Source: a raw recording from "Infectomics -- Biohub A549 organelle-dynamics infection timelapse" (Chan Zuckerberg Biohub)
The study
Live A549 human lung adenocarcinoma cells carrying a fluorescent organelle reporter and a viral-infection sensor are imaged in 3D over time on Mantis, a label-free and light-sheet microscope. With this marker, nine fields were filmed with Zika virus and nine uninfected.

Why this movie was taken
It is one field from the infected well, B1 (Zika virus, MOI 5); the uninfected well is A1. Fields of one well may overlap, so they are not independent replicates. Top panel: fluorescence, green = SEC61B (endoplasmic reticulum), magenta = mCherry infection sensor. From general knowledge, not the record, such sensors are anchored in the endoplasmic reticulum and move into the nucleus once cut by the viral protease. Bottom panel: label-free phase of the same field, one plane. There are 55 frames, 30 min apart, from 3 h to 30 h after infection (taking the archive's time as the first frame); 0.186 µm per pixel. Frame 3 is empty and black. Fluorescence is a projection that may not span the full cell depth, shown with gamma 0.7 and fixed contrast; the brightest parts can saturate. Bleaching, drift and focus are uncorrected.

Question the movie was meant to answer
Do the endoplasmic reticulum, the sensor signal and cell shape change over time after Zika virus is added, and if so when and in which cells?

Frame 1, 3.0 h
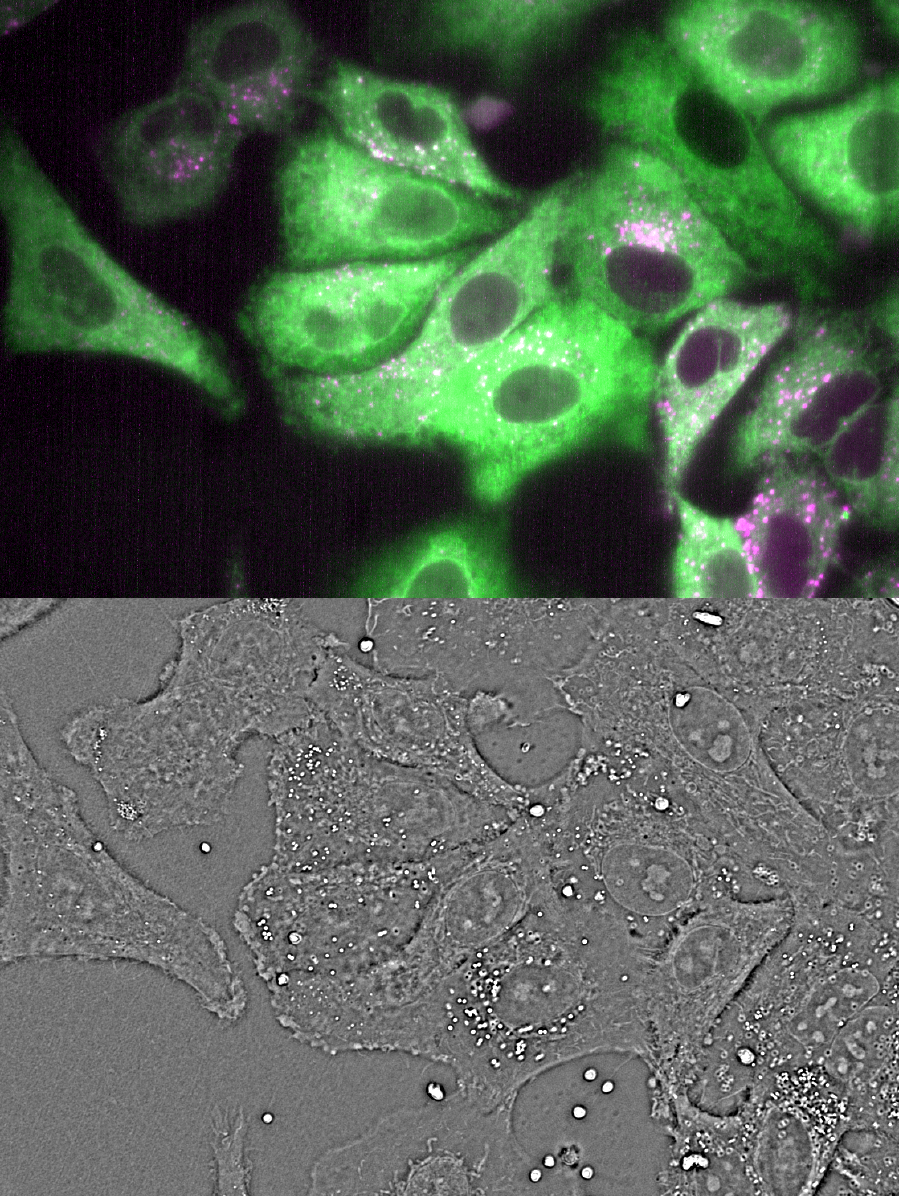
These A549 lung epithelial cells are at the stage when Zika virus should be only starting to use their endoplasmic reticulum (ER). SEC61B belongs to the translocon, through which ribosomes thread new proteins into the ER. From other work, Zika enters by endocytosis, translates its genome at this membrane into one polyprotein, cuts it partly with its NS2B-NS3 protease, and replicates in ER invaginations gathered near the nucleus. That protease should also release the sensor, letting mCherry enter the nucleus.

At 3 h the ER looks ordinary: SEC61B fills the cytoplasm out to the cell margins and outlines the nuclear envelope, with no dense perinuclear mass that would suggest viral factories. Its level differs greatly between neighbours, probably from unequal reporter expression. Most of the sensor is spread diffusely through the ER-filled cytoplasm, as an uncut, ER-anchored protein should be; roughly a fifth lies in bright puncta, clustered beside the nucleus in some cells, which may be lysosomes, where mCherry resists degradation. Most nuclei read about half to three quarters of their own cytoplasm in mCherry, much as in uninfected cells, so this is baseline leakage or out-of-focus light. One cell near the upper margin has an almost mCherry-free nucleus and probably lacks the sensor.

Phase shows spread, attached cells with clear nucleoli and refractile granules, probably lipid droplets or vesicles. Nothing yet identifies an infected cell.

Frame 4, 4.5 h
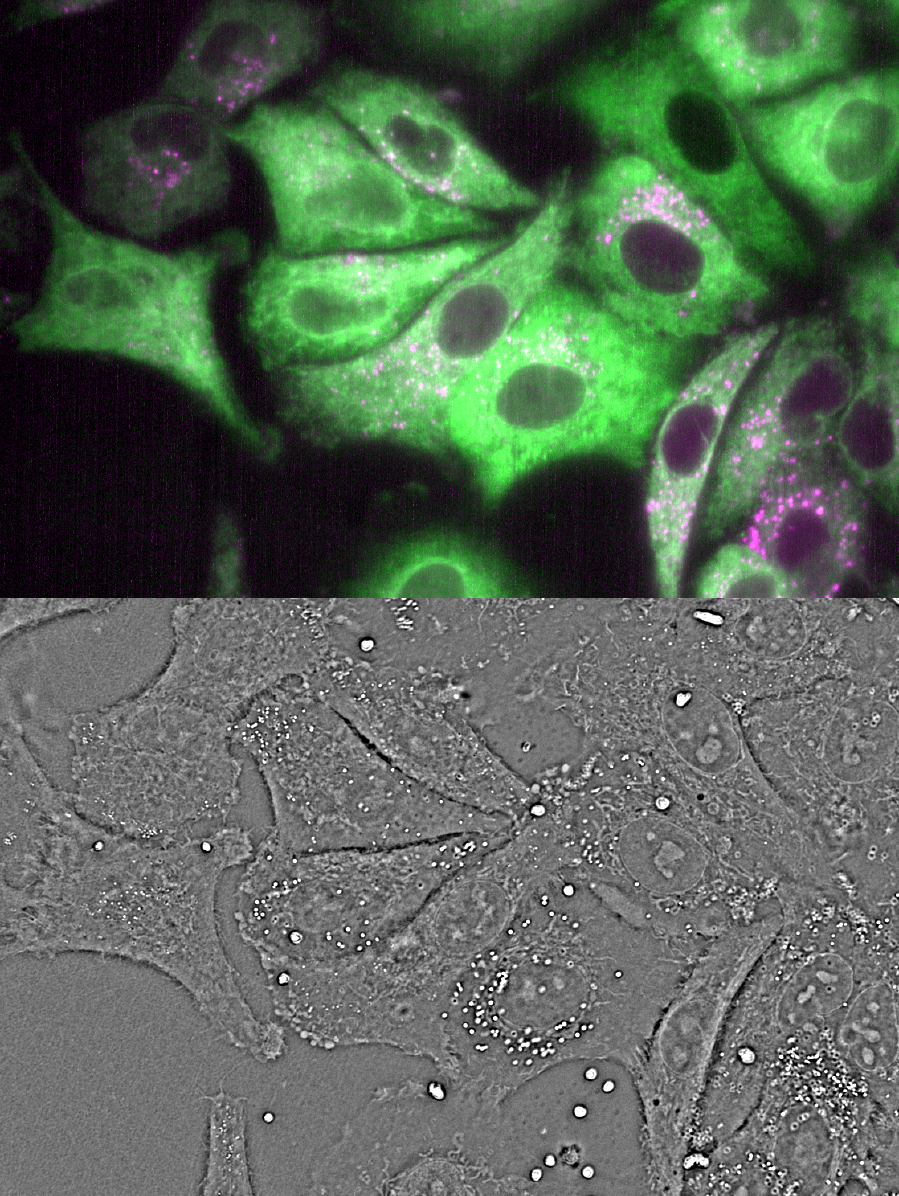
The cells are mainly crawling and reshaping, which uninfected A549 cells also do, so this is not evidence of infection. The isolated cell at the left margin advances its long arm and raises a second one toward its neighbour, both ending in ruffled tips, probably actin-driven protrusions. The cell with the cleft nucleus stretches into a spindle and closes much of the gap beside it, while its nucleus narrows with it.

SEC61B still fills the cytoplasm and outlines the nuclei, so the ER is following cell shape rather than condensing into a perinuclear mass. In the central cell, the tight juxtanuclear sensor cluster loosens into separate puncta around one side of the nucleus. Vesicles moving along microtubules would fit that, and supports the lysosome idea only weakly.

The faint mCherry in several nuclei was there at 3 h and has not clearly risen, as expected if too little viral protease has yet been made. The phase-dense granules still ring the nucleus of the brightest SEC61B cell.

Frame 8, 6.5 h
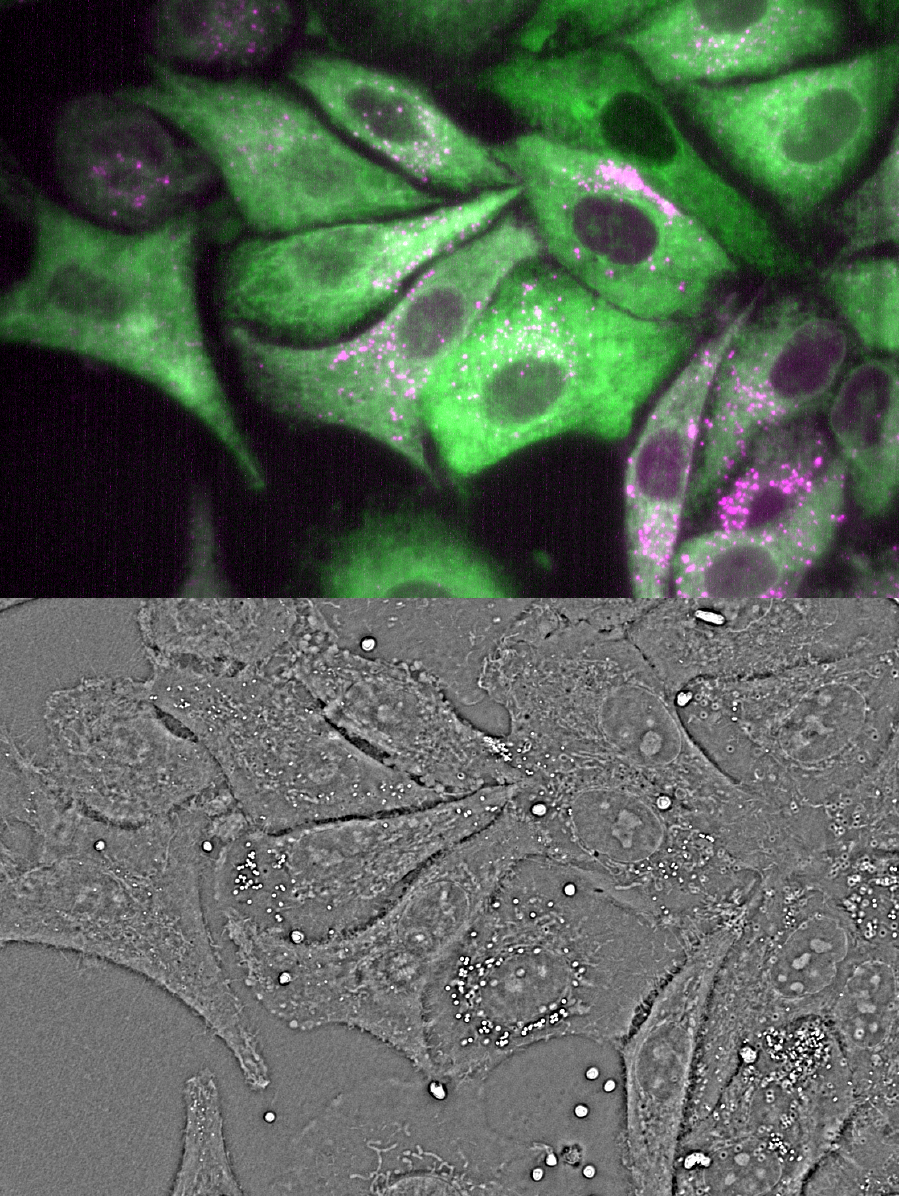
The cells keep crawling and trading contacts, with no sign yet of the sensor being cut. The cell beside the brightest SEC61B cell withdraws its pointed arm from the spot where several tips meet, and by 6 h the central cell has pushed its own corner into that place. SEC61B still spreads through the cytoplasm, without a lasting perinuclear mass.

In the central cell, the puncta regather into a compact crescent against one side of the nucleus, so the earlier loosening was temporary. Motor-driven gathering of lysosomes near the centrosome would explain this, but mCherry alone cannot identify them. Its nuclear mCherry does not clearly rise.

Phase-dense granules and sensor puncta are probably different compartments: the leaf-shaped neighbour gathers granules at its blunt end while its puncta lie mainly toward its tip. Lipid droplets remain plausible for the granules. Blurred nuclear rims in some cells may reflect focus rather than ER loss.

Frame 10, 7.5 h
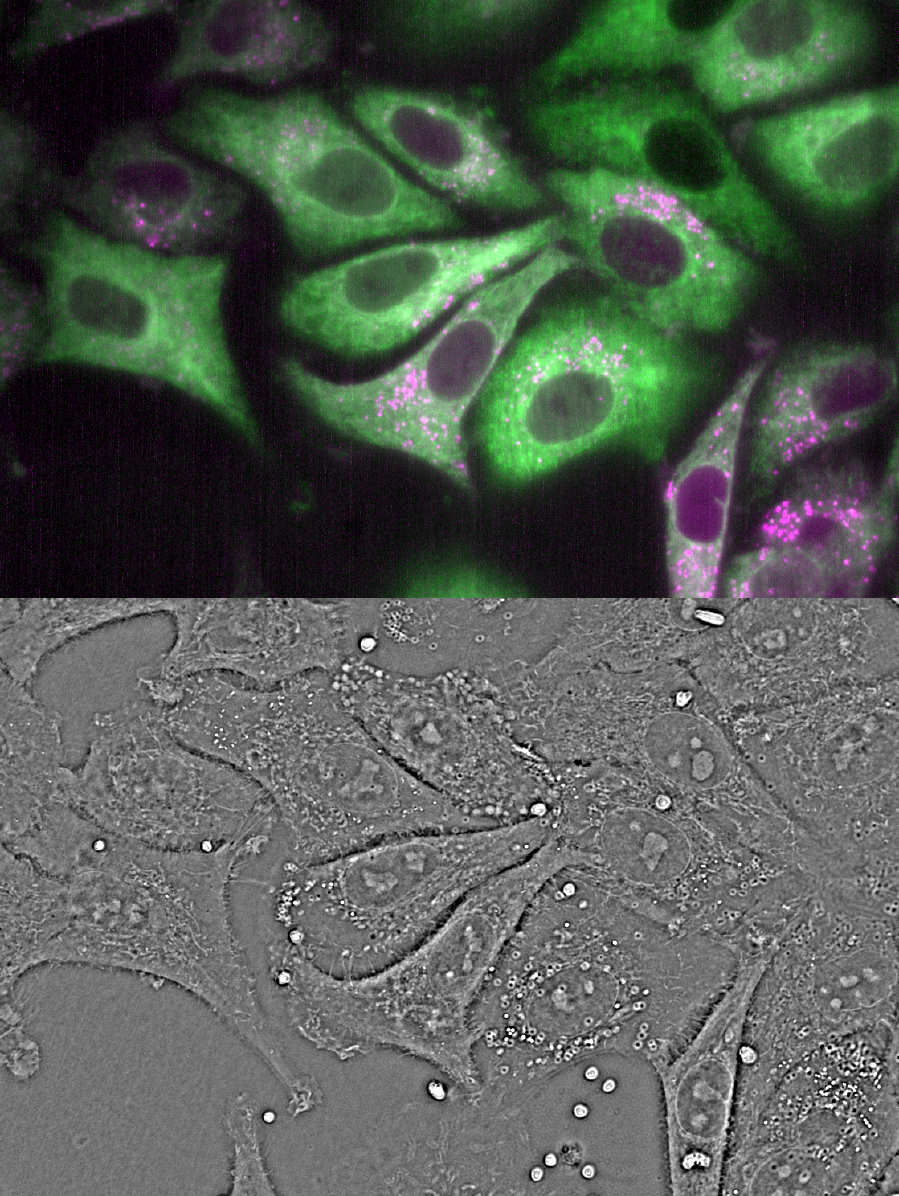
The spindle-shaped cell with the cleft nucleus is now the first candidate for sensor cleavage, but the sign is weak. Its nuclear mCherry has crept up by about a third since 4.5 h, then holds level from 6.5 to 7.5 h, and is still only about 0.7 of the level in its own cytoplasm. Early NS2B-NS3 activity would fit, but this nucleus was already mCherry-positive at 3 h. It stands out now largely because the light-sheet plane has moved to sharper mid-nuclei and removed overlying SEC61B, so this remains provisional until the nucleus overtakes its cytoplasm. A SEC61B-lined fold in this nucleus is probably an envelope invagination carrying ER.

The ER shows no convincing remodelling. The brightest SEC61B cell seems to lose its outer ER, yet phase shows its thin lamella still spread, so the fading is probably focus. Sharp nuclear rims likewise support the earlier view that their blurring was optical.

The cell beside it narrows and sends a slender arm back toward the meeting point. The central cell's puncta loosen but stay on the same side of its nucleus.

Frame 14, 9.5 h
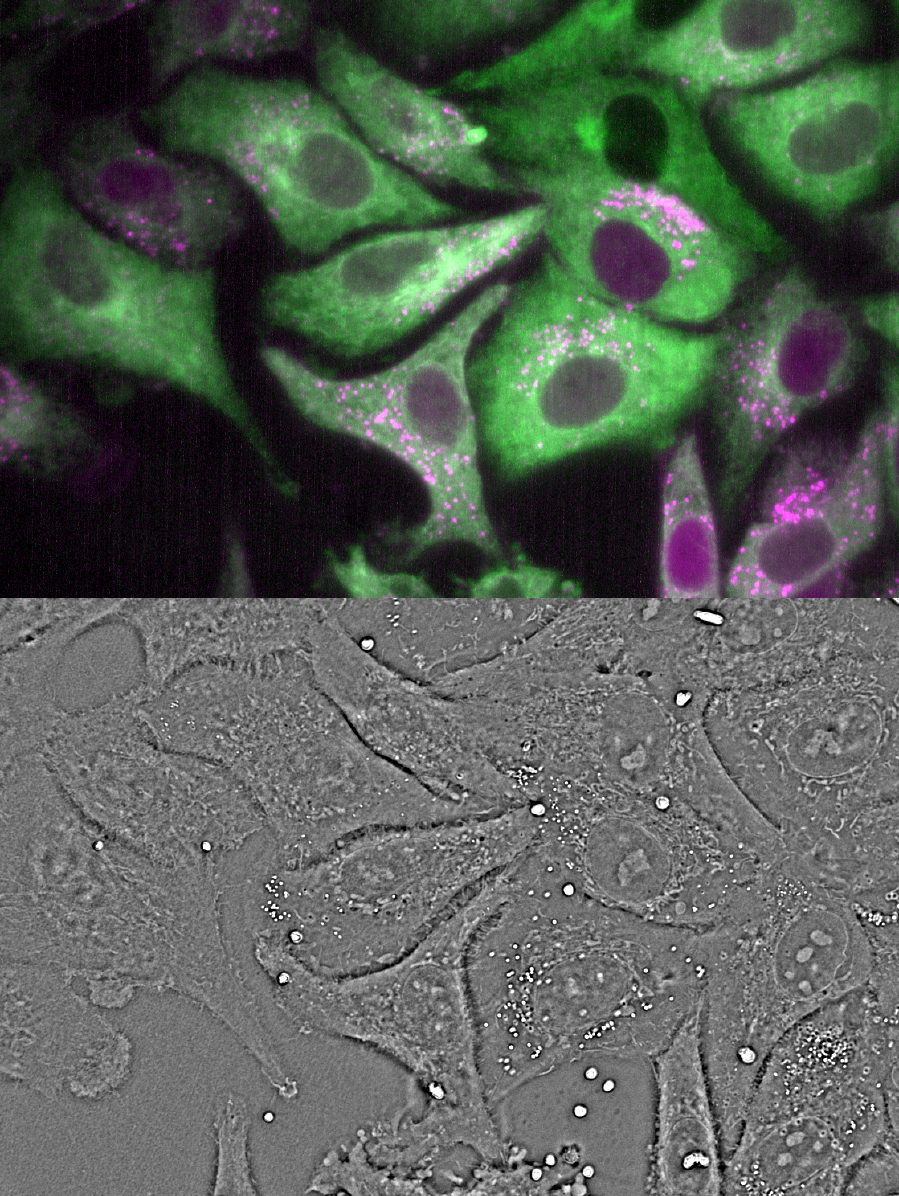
The sensor is now probably being cut in the first cells. In the spindle-shaped cell nuclear mCherry climbs steadily, by nearly half since 7.5 h, and by 9 to 9.5 h it equals the surrounding cytoplasm. In the broad cell near the right margin the nucleus goes from about half its cytoplasm to level with it. The central cell and the brightest SEC61B cell gain only a little, and the mCherry-free nucleus stays dark, so this is not a uniform brightening. The timing fits: in A549 cells carrying a different Zika protease reporter, NS3 protein and reporter cleavage were detectable from 8 h and nuclear entry from 8 to 9.5 h (PMC5850402). Focus could still add to the change.

The brightest cell's ER again reaches its margins as it spreads against its neighbours, supporting the view that its earlier outer loss was optical. No cell shows a stable, dense perinuclear ER mass. The central cell's puncta compact, scatter and regather on the same side of its nucleus.

The spindle cell retracts its tip, and the cell beside the brightest one withdraws its upper arm while extending a lower one. At the lower margin, a previously domed cell gives way at 9.5 h to ruffled, spreading ER-filled lobes, possibly daughters after mitosis, although no division is visible.

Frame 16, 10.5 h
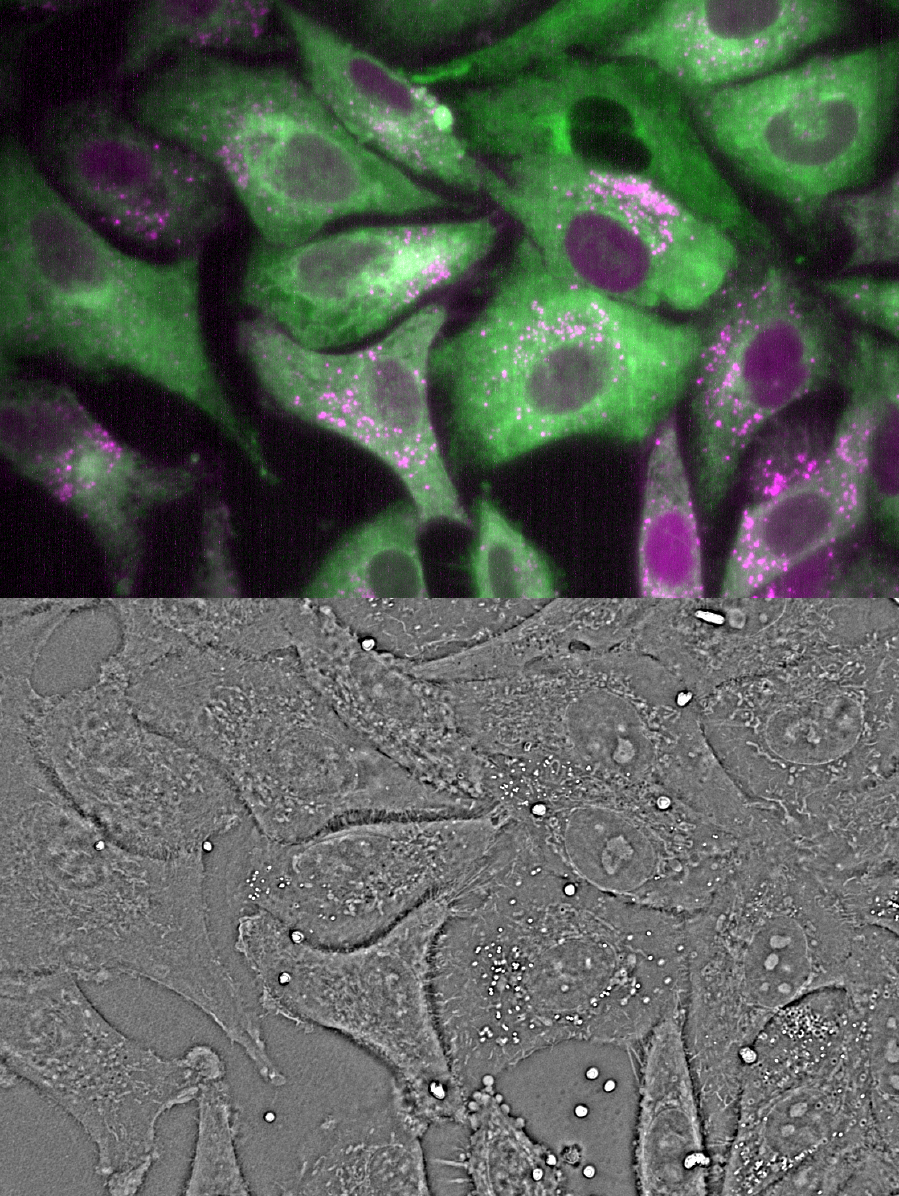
Sensor release continues as the first local ER gatherings appear beside three nuclei. In the spindle cell nuclear mCherry keeps rising and now clearly exceeds its cytoplasm, about 1.4-fold at 10.5 h; the right-margin cell follows at about 1.3-fold. The central cell's nucleus gains more slowly. The slender upper cell's nucleus becomes visibly mCherry-positive, possibly partly because it has come into view.

In the upper right cell, the nucleus becomes slightly notched by 10 h and kidney-shaped by 10.5 h, with SEC61B filling the hollow. In the leaf-shaped cell, ER concentrates beside the nucleus as its tip withdraws from the meeting point, and sensor puncta collect there. In the cell directly above it, ER gathers into a ring around a darker hollow next to the nucleus by 10.5 h. In other work, flaviviruses concentrate ER into perinuclear replication compartments (PMC10754076), but centrosomal crowding, retraction or a shifted focal plane could look similar. The cells with the clearest nuclear mCherry are not the ones gathering ER.

At the lower margin, the ruffled lobes resolve into two adjacent cells with separate nuclei, one still blebbing, which strengthens the case for post-mitotic daughters.

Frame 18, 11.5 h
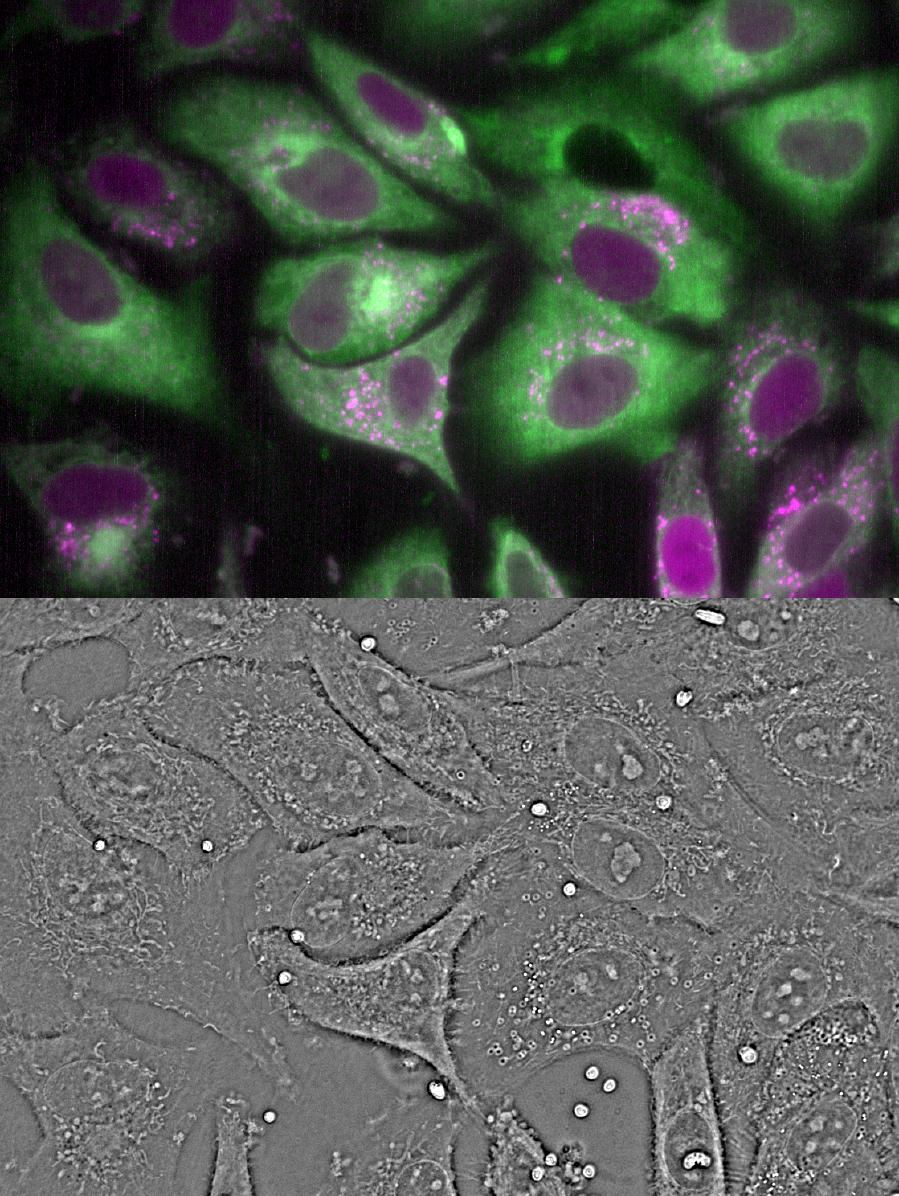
The leaf-shaped cell now offers the best case for local ER reorganisation. SEC61B condenses from a diffuse patch into a compact mass beside its nucleus, over twice as dense as the rest of its cytoplasm, while the sensor puncta spread out around it. Its upper neighbour keeps the looser ER ring beside its nucleus. The lower left cell shows an ER mass ringed by puncta. Early viral factories could look like this, but so could ER and lysosomes crowded around the centrosome, so each mass must persist and grow.

The upper right nucleus is oval again by 11.5 h, so its kidney shape was transient or optical, and I withdraw it for now as a sign of infection.

mCherry is moving into many nuclei in the same few hours. The spindle and right-margin nuclei reach nearly twice their cytoplasm, and the central and brightest cells' nuclei draw level with or pass theirs. The plane has also shifted to mid-nuclei, losing thin ER margins that phase still shows, which exaggerates the contrast. It does not explain the trend: the nucleus above the central cell stays dark, and uninfected nuclei stay near half their cytoplasm. Protease cleavage of the sensor is the likeliest cause.

The cell below the leaf-shaped one thins its lower arm and re-extends its upper one, continuing ordinary shape changes.

